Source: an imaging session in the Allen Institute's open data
# Four motor cortex cells divide up a reward cycle that the mouse did not control

A thirsty mouse was supposed to pull a water port towards its mouth by activating one neuron in its motor cortex. It succeeded on 201 of 206 trials, yet the chosen cell did almost nothing. Its signal was so weak, and its threshold so low, that flicker in the measurement was enough to move the port.

That accident left something worth studying: superficial motor cortex in an animal that waits, senses a port coming closer, and drinks, with no need to produce any particular activity. Four of the 29 recorded cells stood out in following this cycle. Two were bright during the approach and dim during and after licking. One was brightest between trials. The fourth switched on as drinking ended, and its response more than tripled within the first 13 minutes. The largest change in a task response therefore occurred in a cell that had no say over the reward, at a moment when the reward had already been won.

## The circuit and the experiment

The upper layers of motor cortex combine input from sensory cortex, thalamus and frontal areas, and feed the deeper neurons that send commands to the brainstem and spinal cord. Their cells also respond to cues and rewards. A brain-computer interface tests how flexible this circuit is by making reward depend on one "conditioned" cell. In published work with this task, mice raised that cell's activity within tens of trials, roughly doubling it by trial 40, while most neighbours changed little (Daie and colleagues, 2026, bioRxiv preprint).

Here a six-month-old female mouse sat head-fixed in a tube while a two-photon microscope imaged primary motor cortex 120 µm below the surface, around the top of layer 2/3. Three minutes of rest preceded 41 minutes of task. Water restriction had begun five days earlier, so she was probably early in training.

Each trial began with the port withdrawing by 7 mm. A tone followed 0.75 s later. The port then advanced whenever the conditioned cell's fluorescence exceeded a threshold. If it arrived within 10 s, a lick released water. The next trial waited at least 3 s, and then until the conditioned cell's signal was briefly low, which made its start hard to predict. The tongue typically first touched the port 0.35 s before it arrived, and licking ended 1.35 s after the water.

The records name neither the fluorescent indicator nor the cell type. The mouse carried a Cre-dependent Cas9 gene, with no record of any editing. I treat brighter as more active, as for a calcium indicator. Percentages are relative to a cell's own average brightness, which includes light from the surrounding tissue. The signals were small and rolling, with none of the large, isolated transients familiar from pyramidal cells.

## The conditioned cell was rewarded for noise

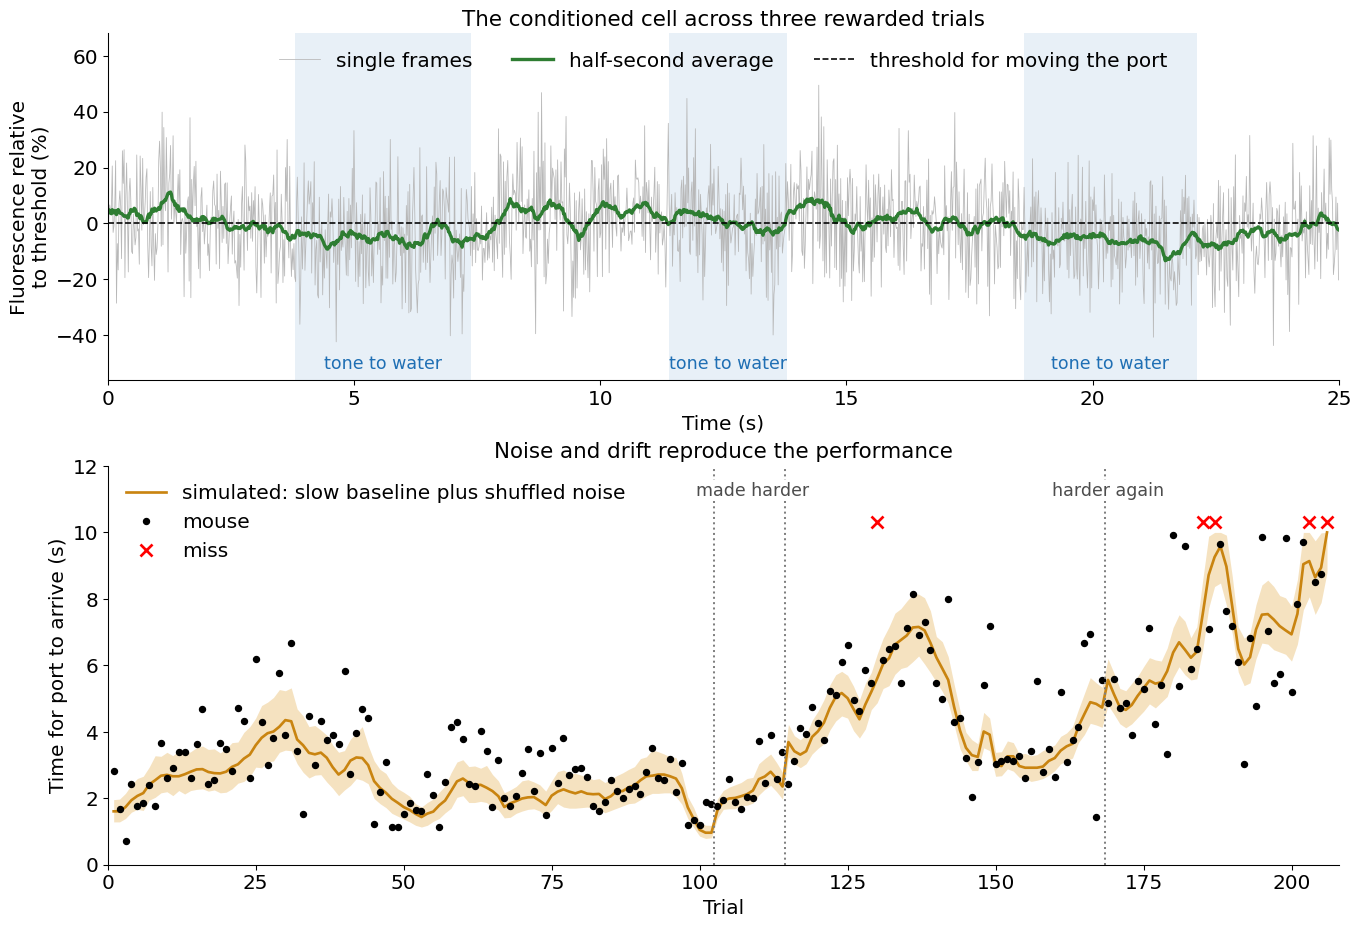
The conditioned cell's fluorescence varied by about 15% from frame to frame, and only about 6% of that variance was signal slow enough to be a calcium response. The threshold sat at the cell's resting median, so 52% of frames crossed it. Upward flickers advanced the port and downward flickers cost nothing. The port worked as a ratchet, and it could arrive even while the cell's average stayed below threshold, as in the first and third trials of the upper panel.

The cell's slow baseline plus shuffled noise would have won 205 of the 206 trials, with a median travel time of 3.1 s against the real 3.5 s. It also reproduces which trials were fast and which slow (lower panel), with a rank correlation of 0.83, against 0.61 from the imposed changes in difficulty alone. Even the cell's resting signal, recorded before the task, would have won every trial. With the flicker averaged out over half a second, the real signal would have won only 88.

The cell made no visible effort. It was 1.4% dimmer during the approach than just before the trial, and unchanged once tissue movement was allowed for. When the port's speed per unit of signal was cut 3.3-fold in three steps, travel time lengthened from 2.7 to 6.7 s.

Two trends could be mistaken for learning. Trials shortened over the first half of the session, but this followed the cell's baseline, which drifted together with that of its neighbours (correlation 0.74). At 17 minutes an abrupt change across the field, apparently a shift of focus, brightened the cell by 11%, and travel times dropped at once from about 3 s to under 2 s. The cell's brightness during trials also crept up slightly over the session, but that trend too disappeared with allowance for movement. A likely reason for the lack of learning is that the port's motion told the circuit almost nothing about its own activity.

## Two cells stay on through the approach and drop with licking

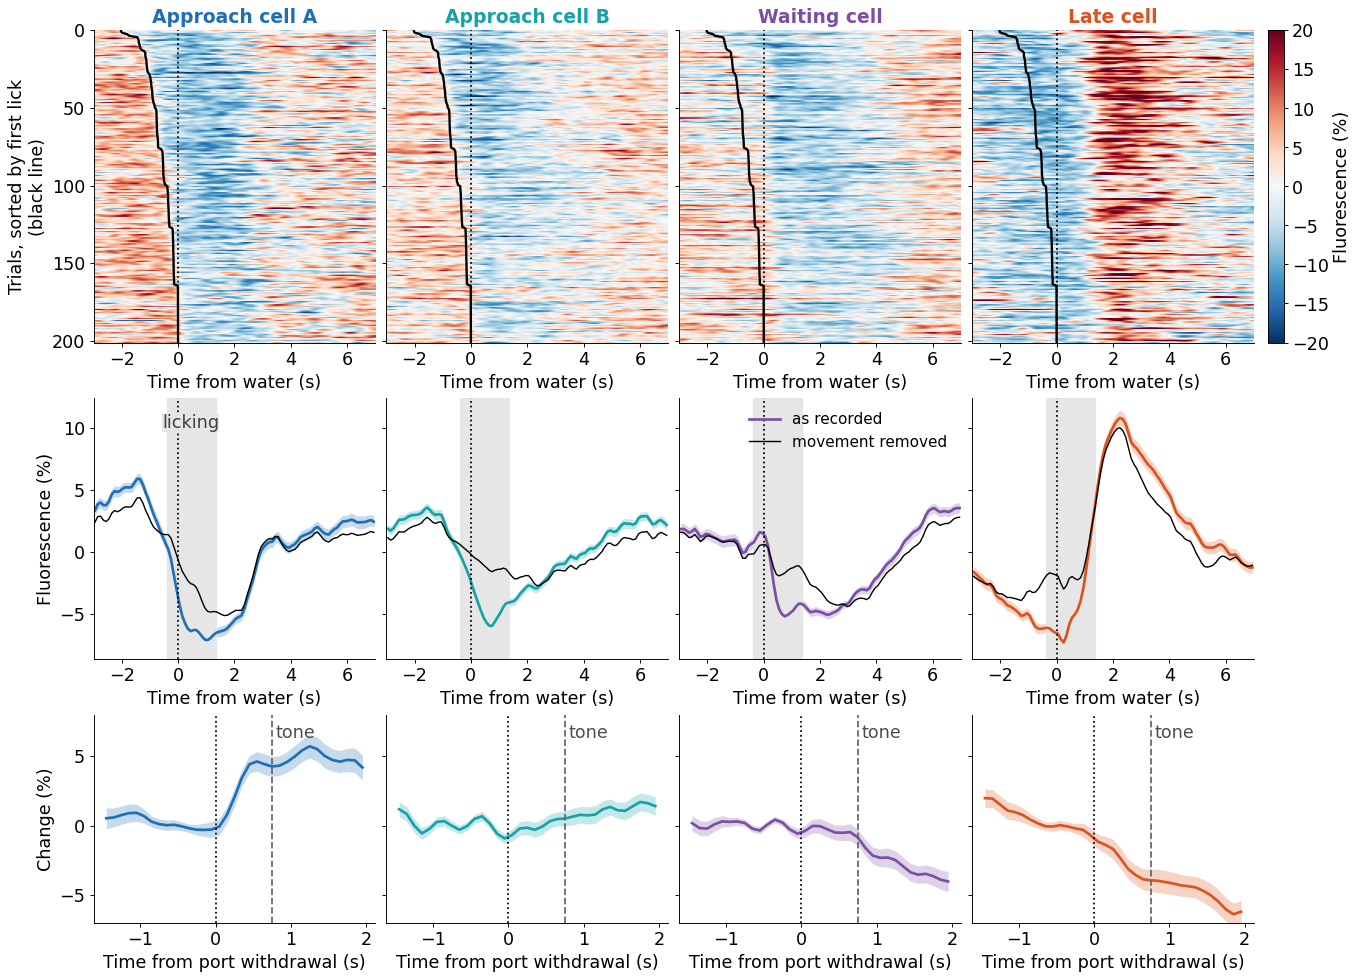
The top row shows every rewarded trial for the four cells, the middle row their averages, and the bottom row the start of trials that followed a long wait. The black curves in the middle row show what remains after removing measured image shifts and fluctuations shared across the field, which probably reflect mostly tissue movement.

Approach cell A responded to the earliest sign of a new trial, the withdrawal of the port. On the 84 trials that followed a long wait, it rose by 4%, reaching half of that in 0.26 s, well before the tone. The tone added nothing measurable (0.4 ± 0.7%, mean and standard error). The cell then held its level without a clear ramp. On trials lasting more than 4.5 s it stood 3.5% above its average in the first second and 4.2% above just before licking. Approach cell B ignored the withdrawal and rose more gently, to 2–3% above its average.

Both cells dimmed when the tongue went out, A by 11.5% and B by 8.6%, and each did so on more than 95% of trials. When the mouse began licking a second earlier, both fell 0.9 s earlier. But licking also moves the brain, and three cells with no lasting response dimmed just as abruptly at the first lick, by about 8%, so this sharp timing may be largely mechanical. Falls of about 6% in A and 3% in B survive correction for movement. The best evidence of a real drop in activity is that it lasted. Both cells were still dim after the licking had stopped and the image had returned to its place, and A stayed low until 2.6 s after the water.

These cells may mark a state of attending to the port without yet acting on it. Sound or whisker contact from the moving port could start that state, and local inhibition recruited by licking could end it. They might instead follow whisking or a braced posture, neither of which was measured. Other work shows that the interval between a cue and a delayed lick is actively shaped in motor cortex, with suppression in the orofacial region and sustained activity in frontal cortex (Esmaeili and colleagues, 2021, Neuron).

## One cell is brightest when nothing is happening

The waiting cell was brightest in long pauses between trials, about 5% above its average. Unlike approach cell A, it held steady while the port withdrew at the end of such a pause. It then dimmed by 2.3% within a second of the tone. The port began its approach at the same moment, so either could be the trigger. Two cells in one small field thus marked the start of the trial about 0.75 s apart, and moved in opposite directions.

The waiting cell dimmed again 0.3 s after the water. This fall kept time with the water, shifting only 0.16 s for each second's shift in the first lick. Two to three seconds after the water the cell was 5% below its level before licking, or 4% after correction for movement. It returned slowly, recovering halfway at 4.5 s.

A steadily active cell that is inhibited by salient events would behave this way. There is a mechanical rival, because this cell was the most sensitive of all to focus, changing by 22% at the 17-minute shift. Movement probably explains much of the first second of its fall after water. The later trough and the dimming after the tone survive correction almost intact.

## A late cell peaks after drinking, and may not need water

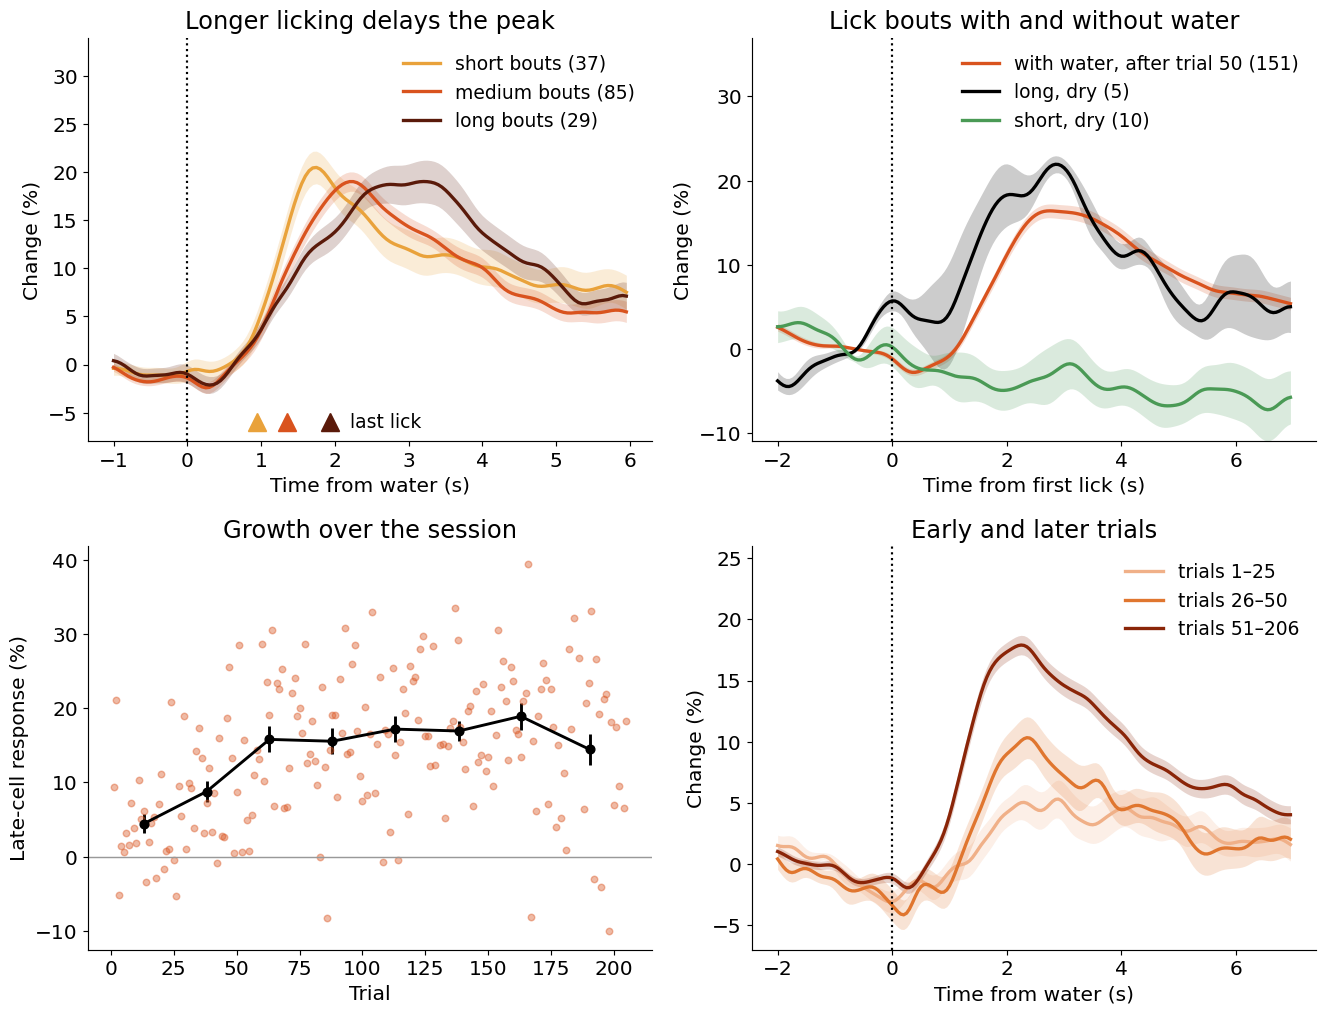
The late cell gave the largest response in the field. It dimmed by about 3% when the port withdrew and stayed dim through the approach and the first licks. It reached half its rise 1.2 s after the water, peaked a little after 2 s, and had fallen halfway by 4.1 s. It rose on 92% of rewarded trials, by 14% on average. Tissue movement explains little of this: 12% remains after correction, and the peak comes when the image is back in place.

The start and the peak of the response kept different time (upper left panel). The rise began just under a second after the water however long the mouse licked, so on long bouts the cell came on while the tongue was still working. The peak waited for the licking to end, and typically came about 1 s after the last lick. When licking stopped 0.9 s after the water the cell peaked near 1.8 s, and when it stopped at 1.9 s the cell peaked near 3 s. Its activity thus builds through the end of a bout, more slowly when the bout is long. These timings cannot say whether it helps to stop the licking or only follows it.

A simple delayed report of water fits poorly. After trial 50, the response averaged 20% when the mouse had licked for more than 0.7 s before the water came, and 12% when the water came almost at once. And five times the mouse made a long bout of 8 to 15 licks and received nothing, four of them on missed trials in which the port stopped just short. The late cell rose after all five, by about 20% on average, at least as much as after water (upper right panel). Ten short dry bouts of three to seven licks produced no average rise, although most came early in the session, when the cell responded weakly anyway.

Five bouts are few, but they suggest that the cell follows a full attempt to drink, whatever its outcome. My guess is that it marks the end of the attempt, perhaps as a release from inhibition, or as part of swallowing or relaxing the body. Signals tied to the ends of lick bouts are known in the cerebellum (Gaffield and colleagues, 2022, eLife), which reaches motor cortex through the thalamus. Nothing here identifies the source.

## The late response triples within minutes

The late cell's response averaged 4.6% over the first 25 trials, 8.4% over the next 25, and 16.5% from then on (lower panels above). It reached this plateau by about 13 minutes and held it to the end.

Better imaging is an unlikely explanation. The growth survived correction for movement, from 3.7% to 14.3%. It was complete before the shift of focus at 17 minutes, which left the response unchanged (16.0% before, 15.5% after), and before the task was made harder. None of the other three cells' responses grew over the same period. Approach cell A's dip, measured at the same point in the trial, shrank from 14% in the first 25 trials to 8% in trials 51 to 100 and stayed smaller. The other two cells' dips also shrank, but later regained much of their size.

The previous trial mattered much less than this slow change. On the plateau, the response was 14% when the last reward had come less than about 10 s earlier and 19% when it had come more than 13 s earlier. About half of the difference came from a higher starting point after short intervals, probably the tail of the previous response, and the rest from a slightly lower peak. The late cell's peak did not predict the speed of the next trial.

Growth with repeated reward has a slower precedent. Over a week of cue-reward conditioning, pyramidal cells in motor cortex habituated to reward, whereas VIP and somatostatin interneurons came to respond to it more reliably (Lee and colleagues, 2022, eLife). The late cell resembles those interneurons in this respect, but that does not identify it. Its growth could reflect strengthening input, easing thirst, or a change in how the mouse drank. Licking after water shortened from about 2 s to 1.3 s early on, though that change was over before the cell's response had finished growing.

## The same cells are already active at rest

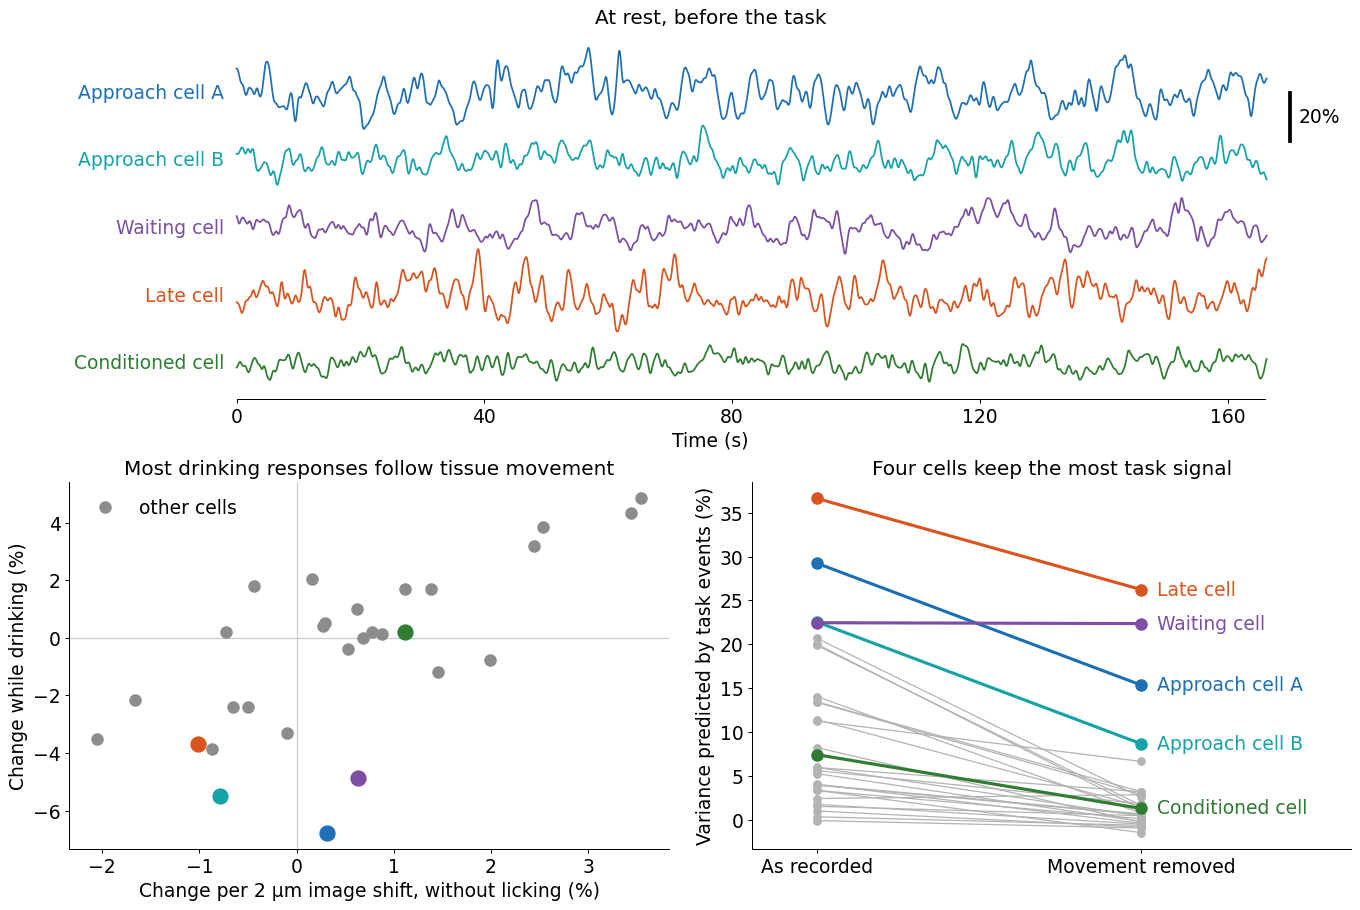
Before any trial had run, the four task cells were among the most variable in the field (top panel). Their signals fluctuated by 4 to 6%, against a median of 2% in the other cells. The two approach cells already rose and fell together, with a correlation of 0.31 at rest and 0.43 in the task. The resting correlation grew to 0.45 after correction for movement, and their frame-to-frame noise was nearly independent, so they are unlikely to be one cell recorded twice. The other five pairings among the four were near zero at rest (0.13 or less in size). The approach pair probably shares an input that operates with or without the task.

The late cell fluctuated as much at rest as in the first minutes of the task, so its weak early response was not that of a silent or poorly seen cell. It rose by 12% or more, from trough to peak, about as often at rest as in the task, 5.8 against 5.7 times per minute. But its 16 resting rises were swings in a continuous fluctuation, and rises of 20% or more were about twice as frequent in the task. The task also set their timing. Sixty-nine percent of all rises fell between 1 and 4.5 s after water, a window covering 28% of the session. The late response thus rides on a cell that is already active, though the resting swings need not share its cause.

## Most other cells mainly report the movement of the brain

Taken at face value, many more cells responded to reward, some brightening and some dimming by up to 5%. But each bout of licking displaced the image by about 3 µm. Across the other 25 cells, the change during drinking was predicted by how each cell's brightness changed when the image shifted without any licking (correlation 0.79, lower left panel).

Task events predicted up to 21% of these cells' variance in held-out stretches of the session. With movement removed, most kept 3% or less, and the best, a weaker likeness of the waiting cell, kept 7%. The four task cells kept 9 to 26% (lower right panel). Image shifts were measured only twice a second, so this correction rests mainly on the fluctuations that the 25 cells share, and would also remove any real activity common to them. Four is therefore an approximate count, and approach cell B is its least secure member.

Even the strongest shared pattern at rest, which might pass for a change in arousal, resembled the pattern produced by the shift of focus (correlation 0.76). Bright cells with small activity signals are especially vulnerable, because sliding a few micrometres through the focal plane changes their light as much as activity does. Such artefacts are a known hazard of imaging behaving mice (Ryan and colleagues, 2020, Journal of Physiology).

## What this session adds

In this one mouse, a few superficial motor cortex cells covered the approach, the aftermath of drinking and the wait, each with its own timing. They did so although reward required nothing of them, and one changed its response threefold in minutes, as quickly as learning appears in the published task. A change of that speed during interface training therefore need not mean that the animal has gained control.

What kind of cells these are remains a guess. Continuous fluctuation and the ability to fall below baseline suggest steady firing, which is typical of parvalbumin and VIP interneurons in sensory cortex (Sachidhanandam and colleagues, 2016, Cell Reports). A weakly responsive indicator on a bright background could give a similar appearance. The cells were also picked by hand, so four in 29 describes this sample and should not be read as the fraction of motor cortex that follows the task.

